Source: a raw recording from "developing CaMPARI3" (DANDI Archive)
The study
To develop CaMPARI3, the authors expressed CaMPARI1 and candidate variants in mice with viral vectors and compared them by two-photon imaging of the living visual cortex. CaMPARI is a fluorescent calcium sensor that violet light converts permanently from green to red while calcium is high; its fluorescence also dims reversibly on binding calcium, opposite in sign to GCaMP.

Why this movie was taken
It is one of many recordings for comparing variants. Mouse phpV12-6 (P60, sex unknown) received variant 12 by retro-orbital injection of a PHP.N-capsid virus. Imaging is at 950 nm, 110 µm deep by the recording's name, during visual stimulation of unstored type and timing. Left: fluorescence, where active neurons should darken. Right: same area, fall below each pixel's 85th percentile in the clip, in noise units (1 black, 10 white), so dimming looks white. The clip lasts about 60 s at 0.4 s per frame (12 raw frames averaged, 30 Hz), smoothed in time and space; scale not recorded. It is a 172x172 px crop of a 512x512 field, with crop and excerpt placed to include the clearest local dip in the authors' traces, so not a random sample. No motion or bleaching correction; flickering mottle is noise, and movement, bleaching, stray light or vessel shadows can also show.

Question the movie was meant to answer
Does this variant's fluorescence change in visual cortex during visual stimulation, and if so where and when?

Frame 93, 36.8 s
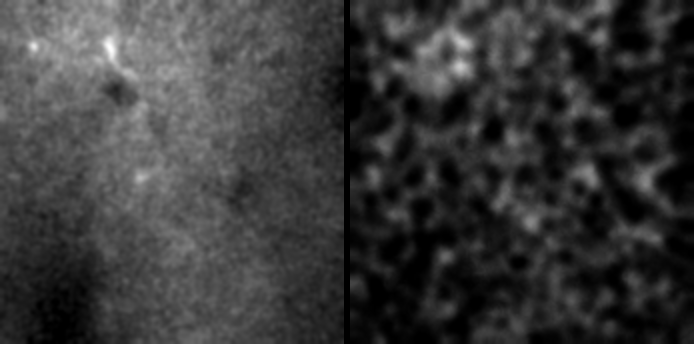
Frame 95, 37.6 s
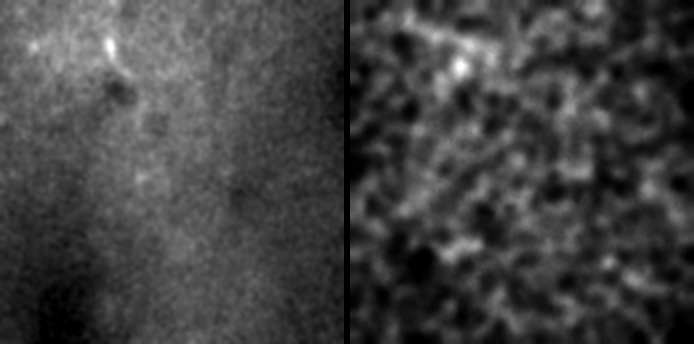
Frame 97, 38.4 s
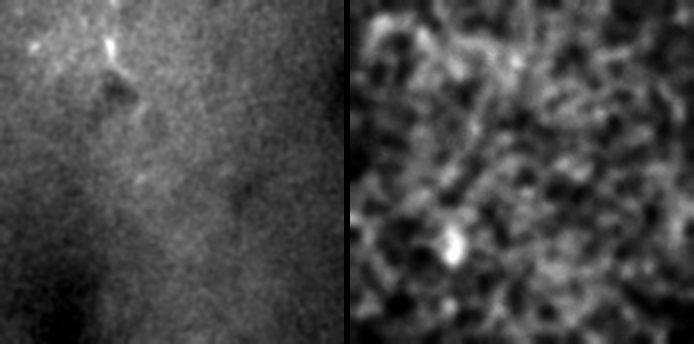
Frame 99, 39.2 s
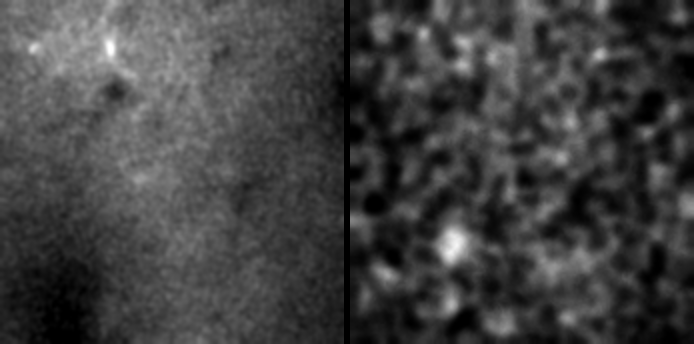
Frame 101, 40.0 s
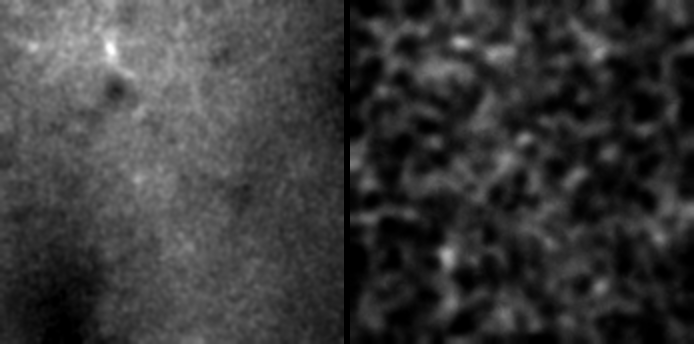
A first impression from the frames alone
One solid local dimming with slow build-up and recovery in place. Frames and measurements: a solid oval in the dimming map begins near 37.2 s, dominates at 38.4-39.2 s (about 9.7% down) and is mostly gone by 40-41 s. A faint compact body in averaged frames loses and regains contrast there. Calcium binding to CaMPARI reversibly dims it, so a weakly labelled soma or thick dendrite under a burst of spikes is the leading inference. It happened once and the excerpt was chosen to contain it, so its rarity cannot be judged here. Half-recovery of about 1.2 s is faster than purified CaMPARI1 (half-time near 2.4 s, PMC6202339), which may reflect brain temperature, the variant, or a part of the dip that is not calcium.

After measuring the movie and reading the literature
One cell-sized patch dims during visual stimulation
A faint, roughly cell-sized body in mouse visual cortex dimmed once by nearly 10% and recovered within about four seconds, probably a neuron becoming active because this calcium sensor darkens with activity, although a small shift in focus is not excluded.

Three tests that would settle the cause could not be run: a calcium-insensitive control, a view of neighbouring focal planes, and the full trace with stimulus times. What is seen is one event in one patch.

Near the right margin of the dark area lies a faint oval body about 15 px across. Between 36.8 and 38.4 s it loses most of its excess brightness, reaching -9.65%, and it is largely back by 40.8 s. The whole field falls 2.5%, leaving about 7% local. It is the largest dip in a matched search, 6.7% against 5.2% for the next, a moderate margin in an excerpt chosen for its dip. Twelve-frame averaging and smoothing can merge noise into blobs and stretch the time course, but would not by themselves explain the largest dip; choice of excerpt inflates its apparent strength.

CaMPARI dims on binding calcium, and V1 neurons with its parent sensor are already reported to dim during gratings (PMC9871923). An active, weakly labelled neuron is therefore the ordinary reading. Compact dips are clear in 4 of 5 other movies, all chosen in the same way.

The main rival is a small shift in focus. Image contrast was at its lowest during the event, and 13 of 17 other structures lost contrast. Against it, the patch lost most, three bright structures gained, and at other times the patch does not follow image contrast. Sideways motion is excluded at 0.05 px, and the rest of the dark margin dims only 1.3-2.0%, so vessel dilation is a poor account of the local part.

Stimulus timing can be partly inferred. A published 4 s grating, 4 s grey protocol fits the recording length. Folded at 8 s, whole-field brightness is lowest at similar phases in 6 of 6 movies from 4 mice. This says nothing about cause: GFP also dims on gratings through blood absorption (PMC12119086). The patch's trough fits that phase, but only 4 of 6 movies have their largest local dip there, and the patch falls strongly in 1 of 7 cycles. A direction-tuned cell could do this, since a direction returns after 64 s if shown in sequence; that is untested.

Recovery speed cannot be read as a sensor property. Half-times from 0.1 to 1.6 s fit once smoothing is included; the best fits are faster than CaMPARI1's 2.4 s, which counts somewhat against a purely calcium-driven dip.

Verdict: observation confirmed; calcium probable, about 60%; ordinary in kind.

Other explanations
1. Small axial movement taking the body out of focus (about 22%). For: overall image contrast is the lowest of the clip at 38.0-38.8 s (about 0.92, mean 1.0, SD 0.037); of 17 other measured structures, 8 of 11 bright ones lost contrast and 5 of 6 dark ones became shallower, mostly by under 2 SD; one on the same dark margin (153,53) fell from 13.2 to 9.1%, z -2.5. Against: 3 of 11 bright structures, all upper left, gained contrast; the patch loses proportionately most (12.4 to 5.3%, z -3.1); outside the event, patch brightness does not follow image contrast (r -0.11). A field-wide calcium or haemodynamic dimming could also lower contrast.
2. Vessel dilation or absorption (about 9%). For: the patch borders a dark area; GFP also dims on gratings in V1. Against: the other margin does not dim selectively and its right edge moves 0.5 px; the 4-px shift of the upper edge is not a clean vessel measure because its columns adjoin the patch. This is a strong rival for the field-wide 2.5%, not for the local 7%.
3. Noise with selection of the excerpt (about 6%): 6.7 against 5.2% for both the next dip and the largest brightening.
4. Sideways displacement (about 1%): shift at most 0.05 px; no bright flank as large as the dip.
Other causes about 2%. Bleaching does not recover in seconds and stray light adds signal (established knowledge).

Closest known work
PMC9871923 (opened, methods and V1 passages; figures not seen): nearest. V1 neurons with CaMPARI1 or CaMPARI2, 950 nm, 30 frames/s, 4 s gratings with 4 or 8 s grey; both sensors 'exhibited fluorescence decreases during the presentation of a visual stimulus in some of the recorded neurons', larger for CaMPARI1. Same: sensor family, area, wavelength, sign. Differs: local AAV, parent sensors. Its text cites Figure 4 for such data. What is left as new: only that one such dip is seen with variant 12 after systemic PHP.N delivery.
PMC6202339 (opened in part): V1 imaging of CaMPARI2 at 950 nm with 4 s gratings and 8 s blank; CaMPARI1 k_off 0.29 /s and dF/F 5.9 in Table 1. Differs: CaMPARI2, purified-protein kinetics.
PMC12119086 (opened in part): GFP dims on grating onset in V1, attributed to haemodynamic occlusion. Same sign as the field-wide dip; calcium-insensitive.
PMC10570384 (opened in part): CaMPARI2 photoconversion maps; 4 s + 4 s gratings with jGCaMP7s. Not this measurement.

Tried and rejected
- 12 s stimulus cycle: cross-movie coherence 0.25 against 0.56 at 8 s.
- Vessel-edge sweep: other margin bands dim 1.3-2.0%.
- Sideways motion: no shift at the event.
- Dark-contour area rise (about 2520 to 3054 px): a fixed threshold grows whenever the field dims, so it is not a vessel measurement.
- Patch responds in every cycle: strong in 1 of 7.
- Local dips locked to the 8 s cycle: 4 of 6 movies in the 6.0-6.8 s window, not claimed.
- Pairwise whole-field correlations: mixed (main-other2 r 0.65, main-other3 r -0.14).
- Main movie alone: best period 13-13.5 s, not 8 s.
- Deriving a sensor off-rate: undetermined.
- Withdrawn from my first draft: that bright structures elsewhere do not fade; 8 of 11 did.
- Registration first failed on a software argument, rerun as a check.

